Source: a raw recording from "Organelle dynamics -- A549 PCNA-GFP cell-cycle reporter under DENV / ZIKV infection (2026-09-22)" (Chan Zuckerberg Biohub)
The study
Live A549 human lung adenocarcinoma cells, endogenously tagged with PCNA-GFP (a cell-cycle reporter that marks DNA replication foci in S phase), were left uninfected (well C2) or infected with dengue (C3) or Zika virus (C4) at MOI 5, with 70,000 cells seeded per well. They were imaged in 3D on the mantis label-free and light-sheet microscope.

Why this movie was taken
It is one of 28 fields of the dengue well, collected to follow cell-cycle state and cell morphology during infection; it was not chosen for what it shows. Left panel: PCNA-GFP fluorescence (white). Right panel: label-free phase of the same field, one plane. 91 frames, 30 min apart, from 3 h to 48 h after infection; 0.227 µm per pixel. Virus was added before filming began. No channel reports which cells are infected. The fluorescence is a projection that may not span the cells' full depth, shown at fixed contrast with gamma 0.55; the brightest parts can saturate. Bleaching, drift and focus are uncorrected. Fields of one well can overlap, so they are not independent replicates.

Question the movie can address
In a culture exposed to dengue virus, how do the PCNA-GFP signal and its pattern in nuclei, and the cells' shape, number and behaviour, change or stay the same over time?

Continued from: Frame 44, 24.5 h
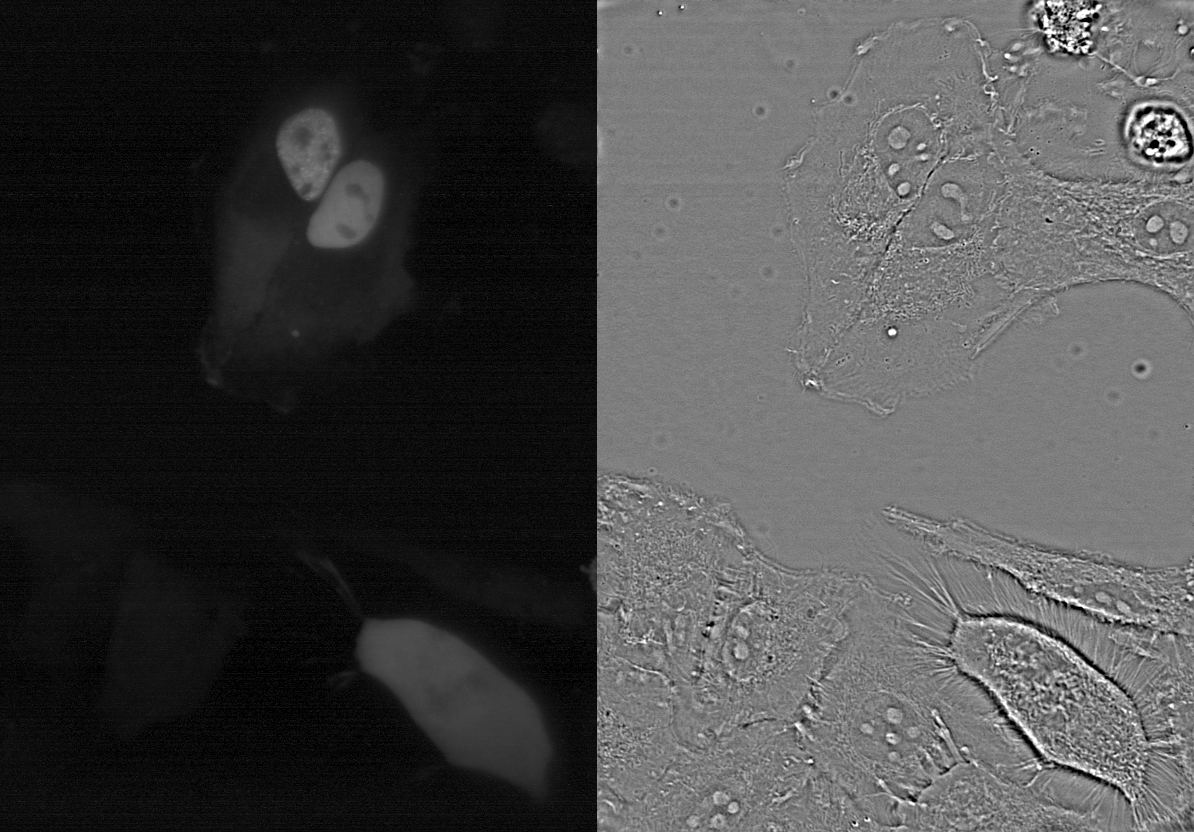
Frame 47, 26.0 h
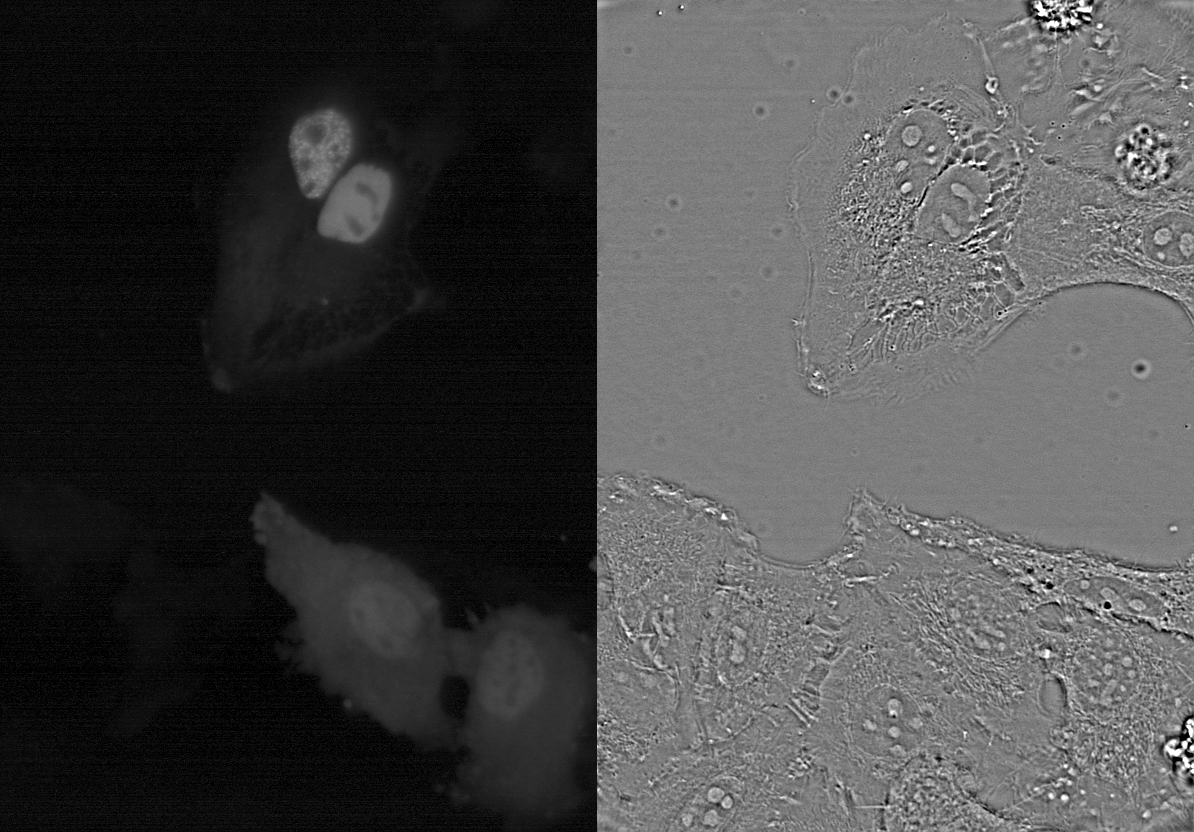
The cell with the prolonged S phase completes mitosis, so slow replication did not cause a lasting mitotic block. By 25.0 h it is round, with a narrow PCNA-excluding metaphase plate. By 25.5 h two daughters are separate and respreading with ruffled, blebby margins; one extends along the PCNA-filled strand left on the mother's footprint. At 26.0 h both have oval nuclei moderately enriched in PCNA, with small nucleolar gaps, as envelopes re-form and import resumes. A PCNA-containing link joins them, either a bridge or renewed contact. Just below, a GFP-dim cell contracts at 25.0 h and is split by a cleft at 25.5 h before flattening, probably another division.

The older upper sister remains in S phase, its foci sharper; the lower stays smooth, still without S-phase foci about 16 h after division. Their central cytoplasm becomes granular and ridged, with dark gaps in the lower cell's cytoplasmic PCNA, perhaps vacuoles or folds. This is not specific to dengue.

One compact body loses its outline and collapses into granules, strengthening the case for death. The other remains compact at the field edge.

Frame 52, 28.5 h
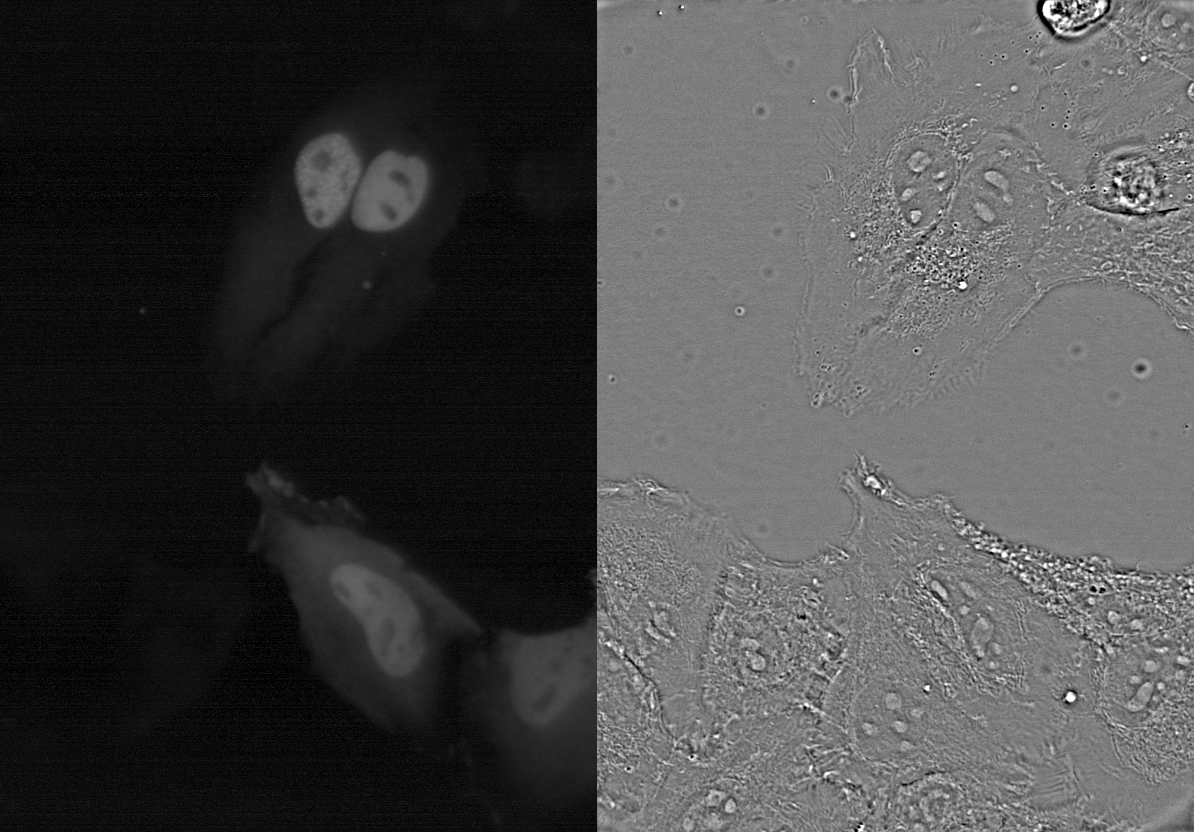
The new daughters of the slow-replicating cell rebuild their nuclei and enter early G1. In the fully visible daughter, PCNA import raises the nuclear signal while the cytoplasmic pool falls; the nucleus lengthens, and its PCNA gaps consolidate around larger nucleoli. The PCNA link to its sister fades by 27.0 h and the cells part, consistent with abscission or loss of contact. A ruffling margin shows active motility at the free edge.

The older upper sister stays in S phase. Its foci become finer and lower in contrast by 27.0–28.5 h, without the coarse late-S clusters, though focus may contribute. Its sister remains smooth, apparently in G1 over 18 h after division. That cell's ridges and cytoplasmic gaps vanish by 27.0–27.5 h as it flattens, which favours reversible folding over lasting vacuolation. The nuclei come to lie side by side, above a granular zone where organelles probably gather.

The collapsed granular body broadens without recovering a clear cell outline, still consistent with death.

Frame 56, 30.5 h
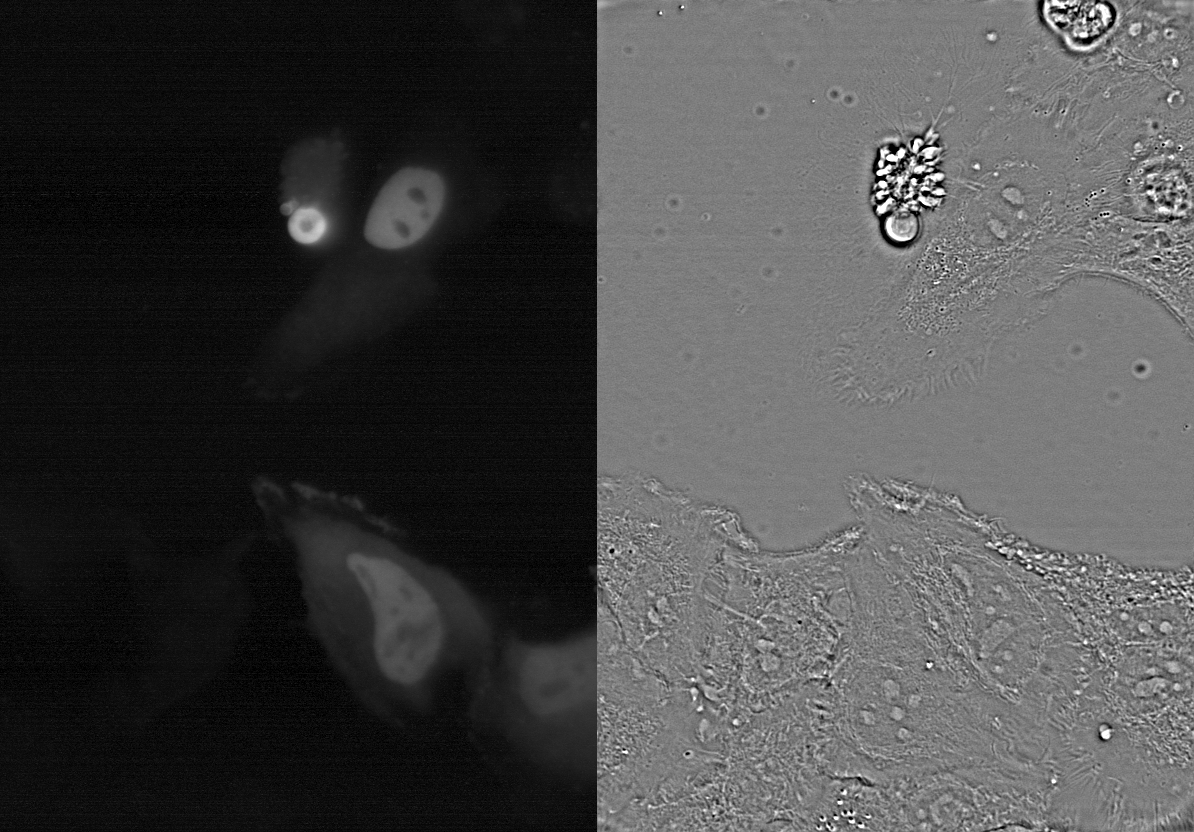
The older upper sister dies during S phase, and this is the clearest death so far. At 29.0 h it is still flat, with fine PCNA foci, and it has spent about 10 h in S phase without reaching the coarse late pattern. By 29.5 h it has torn back from its footprint and is blebbing, and its nucleus has shrunk and crumpled. By 30.0 h the nucleus is a compact sphere beside the blebbed cell body, with PCNA in a bright shell around a dimmer core. A small PCNA-containing fragment lies beside it at 30.5 h.

PCNA stays concentrated in the collapsing nucleus rather than spreading through the cell as in the earlier mitoses, which argues against division. Rapid shrinkage, blebbing and nuclear condensation favour apoptosis, probably driven by caspases and actomyosin. Nuclear area falls from about 200 to under 90 µm² while mean PCNA signal roughly doubles, so the brightening reflects compaction, not new protein; the core may be condensed chromatin or nucleolar remnant that excludes PCNA.

Infection, replication stress or light damage could be the trigger. Its sister stays spread with smooth PCNA, apparently in G1 over 20 h after division, so their fates differ despite shared exposure. The younger daughter's nucleus remains smooth, consistent with G1.

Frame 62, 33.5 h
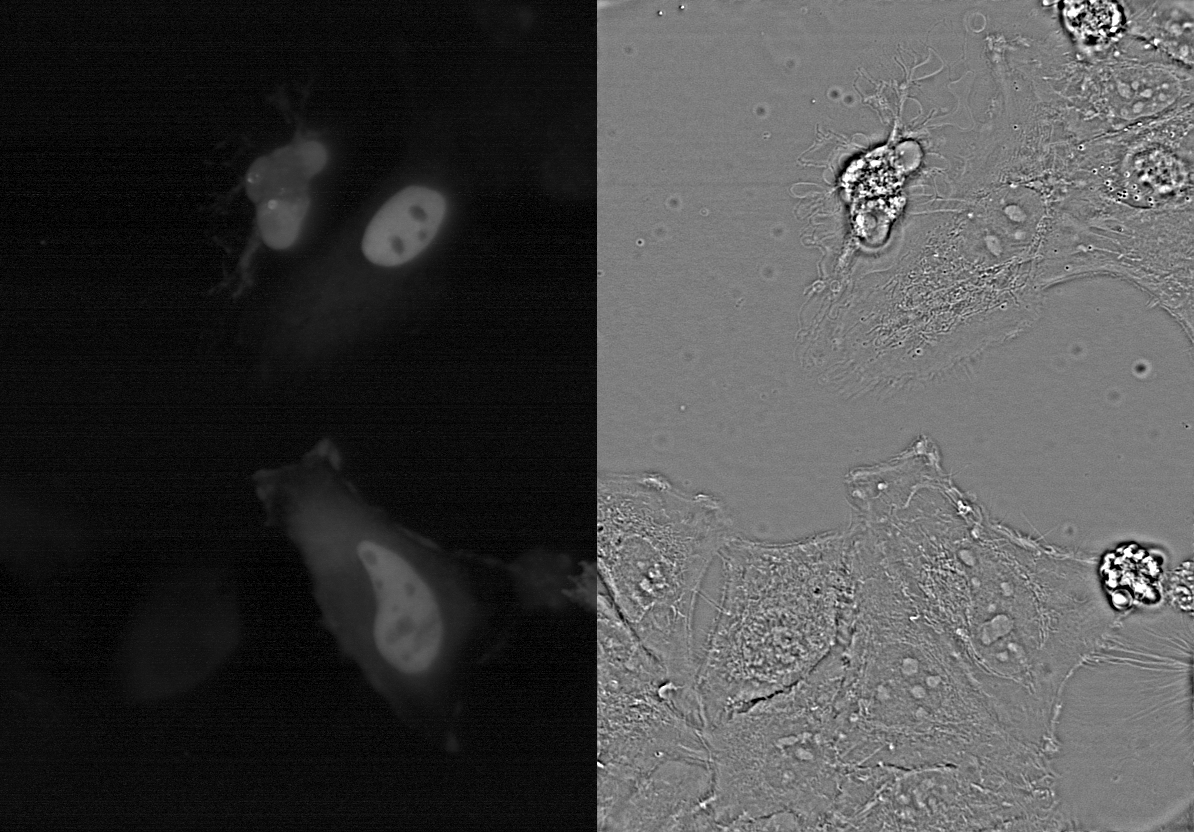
Death spreads beyond the first apoptotic cell, which now loses what was left of its nuclear compartment. Its shrunken nucleus holds concentrated PCNA through 33.0 h, but by 33.5 h the signal drops abruptly and is nearly even across the lobed body. Rupture of the nuclear boundary, and probably leakage through a failing plasma membrane (secondary necrosis), would explain this. PCNA-containing branched strands extend from the body, perhaps retraction fibres or apoptotic protrusions.

Beside the younger daughter, a GFP-dim cell has contracted by 32.5 h into a grape-like blebbed body between taut fibres. It stays blebbed without forming clear daughters, so apoptosis is likelier than mitosis. The other daughter of the slow-replicating cell still shows its nucleus at 33.0 h but has withdrawn by 33.5 h, exposing fibres at the field edge; its fate is unresolved.

The surviving older sister remains smooth, apparently in G1 over 23 h after division, and the visible younger daughter is also smooth and ruffling. Dengue could contribute, but nothing here identifies the cause.

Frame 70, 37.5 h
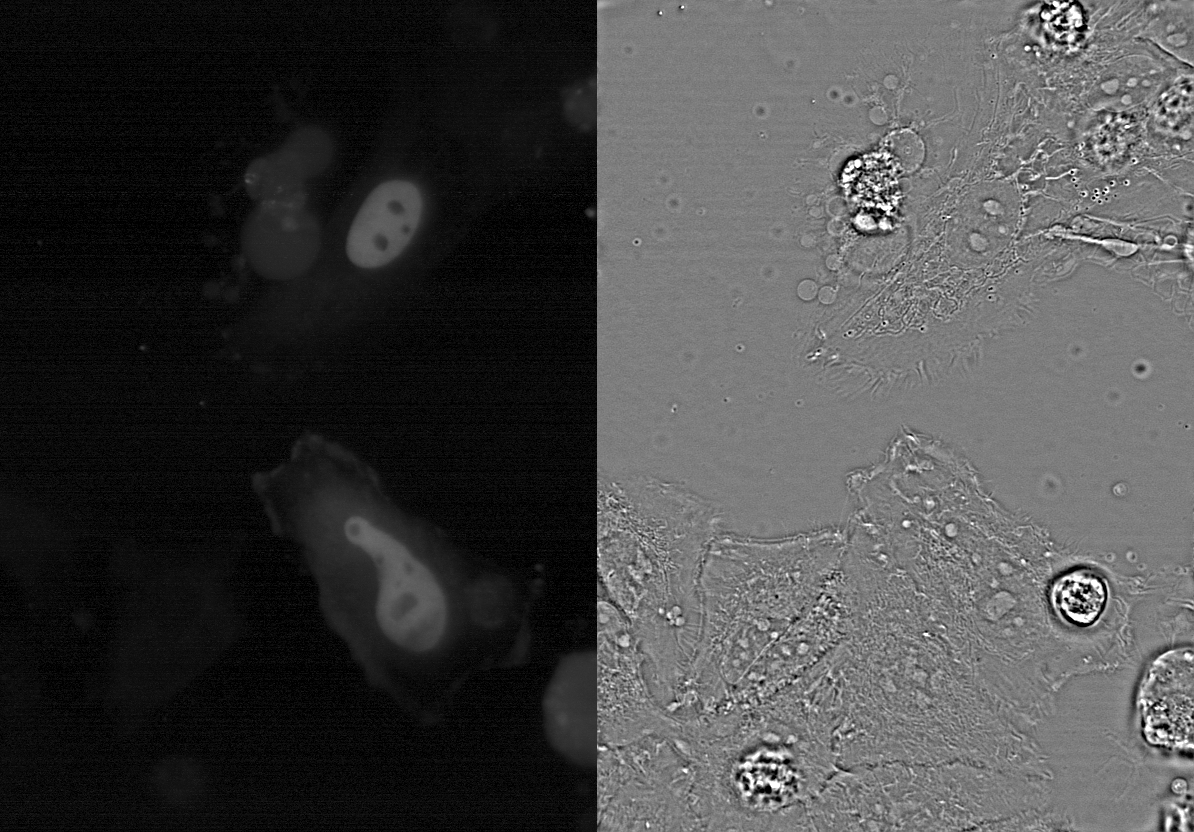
Death and division continue side by side. A GFP-dim cell beside the younger daughter rounds at 34.0 h, with a metaphase plate in phase and PCNA spread through it, and by 35.0 h is two respreading cells, so cells here still divide after more than a day of dengue exposure. Death also takes in more GFP-dim cells: the broad neighbour beside the surviving older sister is flat at 35.5 h, but at 36.0 h it has torn loose in a mass of blebs and then retracts to the field edge, leaving a swollen tether; and a granular dead body lies over the lower cluster from 34.5 h.

The S-phase casualty moves further into secondary necrosis. Its lobes swell into pale balloons, its strands bead into vesicles and its PCNA fades, as expected of leaking membranes and water influx, with some bleaching possible. The grape-like body beside the younger daughter condenses to a smooth sphere at that cell's margin; engulfment is possible but not shown. A swollen, PCNA-filled cell stays round at the field edge from 34.5 h, probably the slow-replicating cell's other daughter dying.

The surviving older sister remains smooth, over 27 h after division, suggesting a long G1 or quiescence. The younger daughter's nucleus, also without foci, narrows to a knob around a nucleolus, probably under cytoskeletal force.

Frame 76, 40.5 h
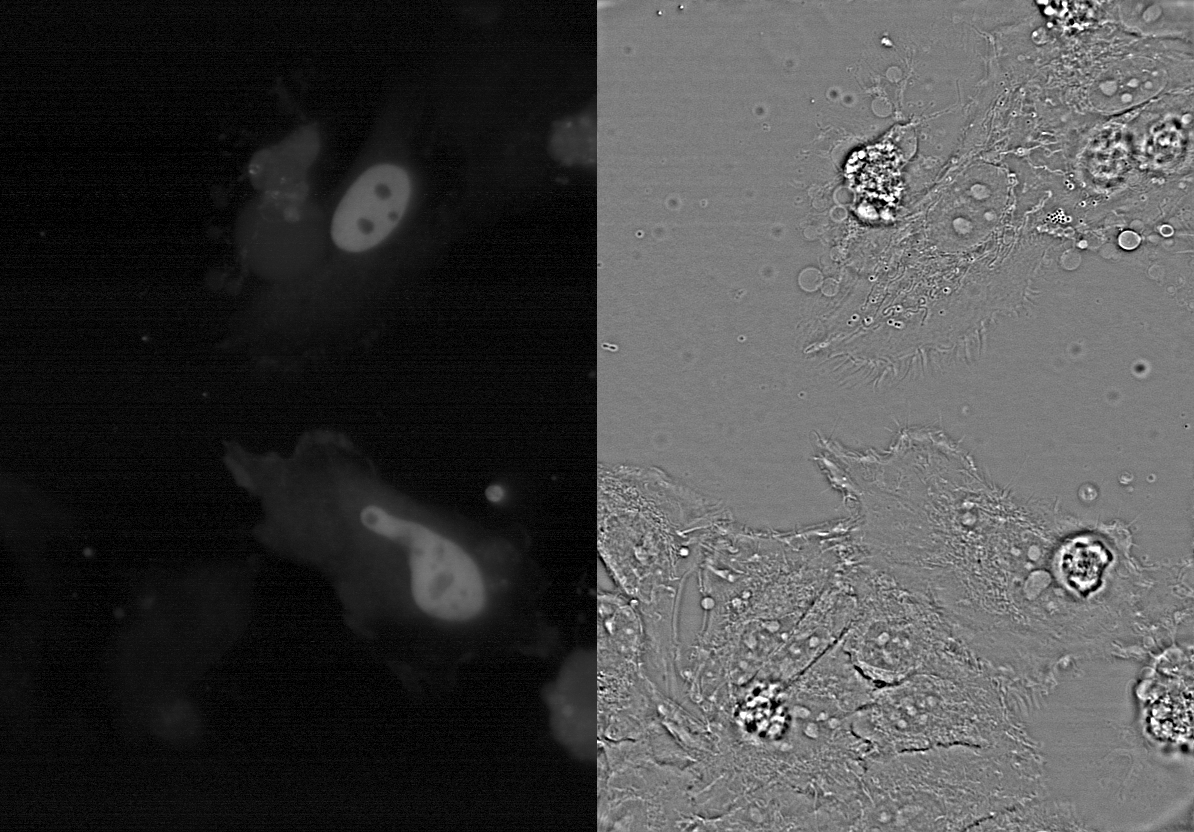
Division continues beside cells that are falling apart. A GFP-dim cell next to the younger daughter contracts onto short retraction fibres at 38.0 h with condensed, irregularly arranged chromosomes, and at 38.5 h two parallel chromosome sets are moving apart across its centre, which is anaphase. By 39.0 h two flattened daughters meet along a clear border, and their nucleoli re-form over the next hour. It divided without rounding fully, so at least some cells complete mitosis at about 39 h.

The S-phase casualty's balloons shrink and become angular while its PCNA fades further, as expected if their membranes ruptured and the contents leaked. The swollen cell at the field edge becomes lobed and granular from 38.5 h, supporting death. A bright cluster beside it is present only at 38.5 h, probably drifting dead-cell material.

The younger daughter keeps smooth PCNA 15 h after division and extends a protrusion, its knobbed nucleus still stretched. The condensed sphere at its margin turns irregular but is not cleared. The older sister also shows no foci, now about 30 h after division.

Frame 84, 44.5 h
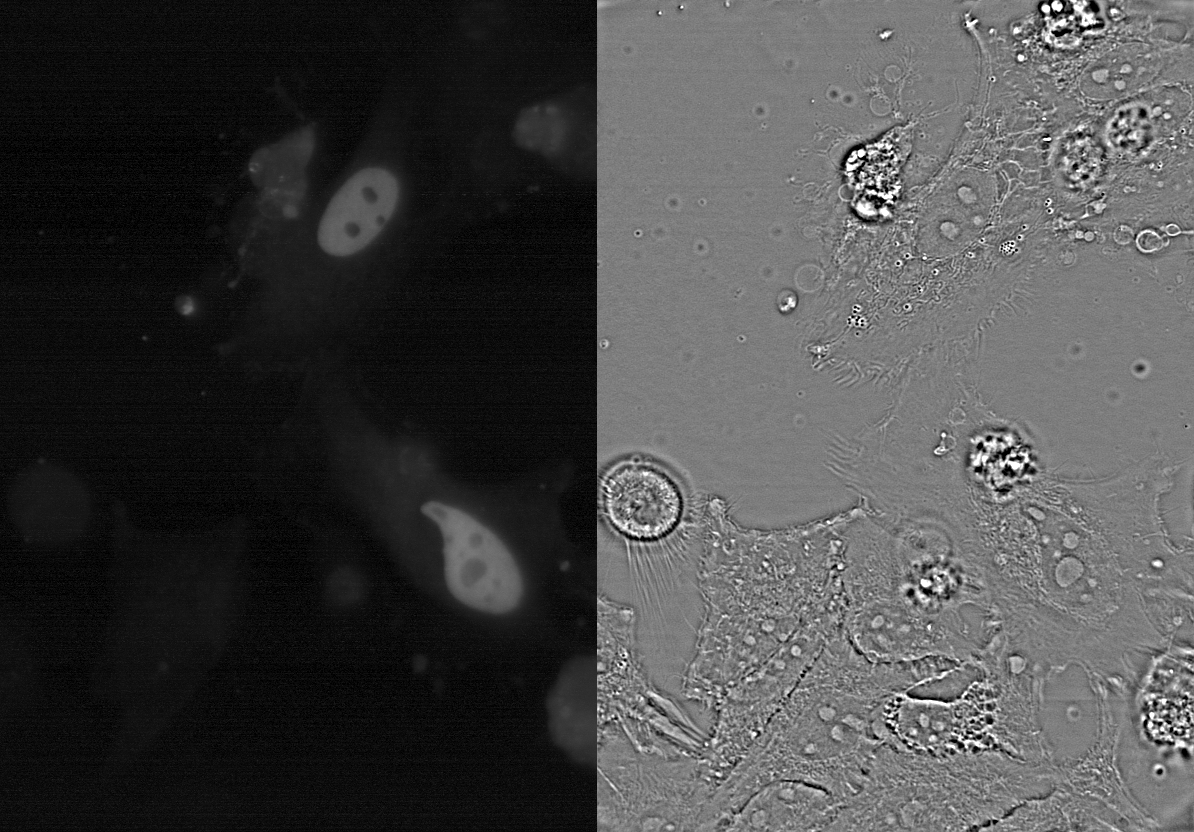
The younger daughter's nucleus relaxes while its cell polarizes. The knob holding a nucleolus persists through 43.0 h, thins by 44.0 h and is a short hook by 44.5 h, as if its contents were drawn back into the main nucleus. PCNA stays nuclear, so there is no sign of lasting envelope rupture; released cytoskeletal tension probably explains the recoil. The cell meanwhile withdraws one lamella and extends a thin protrusion toward the older sister. Neither nucleus shows replication foci, about 19 h and 34 h after division.

The condensed corpse loosens into granules and moves across the younger daughter; riding on its surface or engulfment could explain this. At the field's edge a GFP-dim cell is round and smooth at 44.5 h, with even PCNA and long retraction fibres, probably mitotic, though no plate is clear. The two likely daughters of the 39 h division draw apart around a gap; one gains granules or vacuoles around its nucleus, suggesting stress, but not specifically dengue.

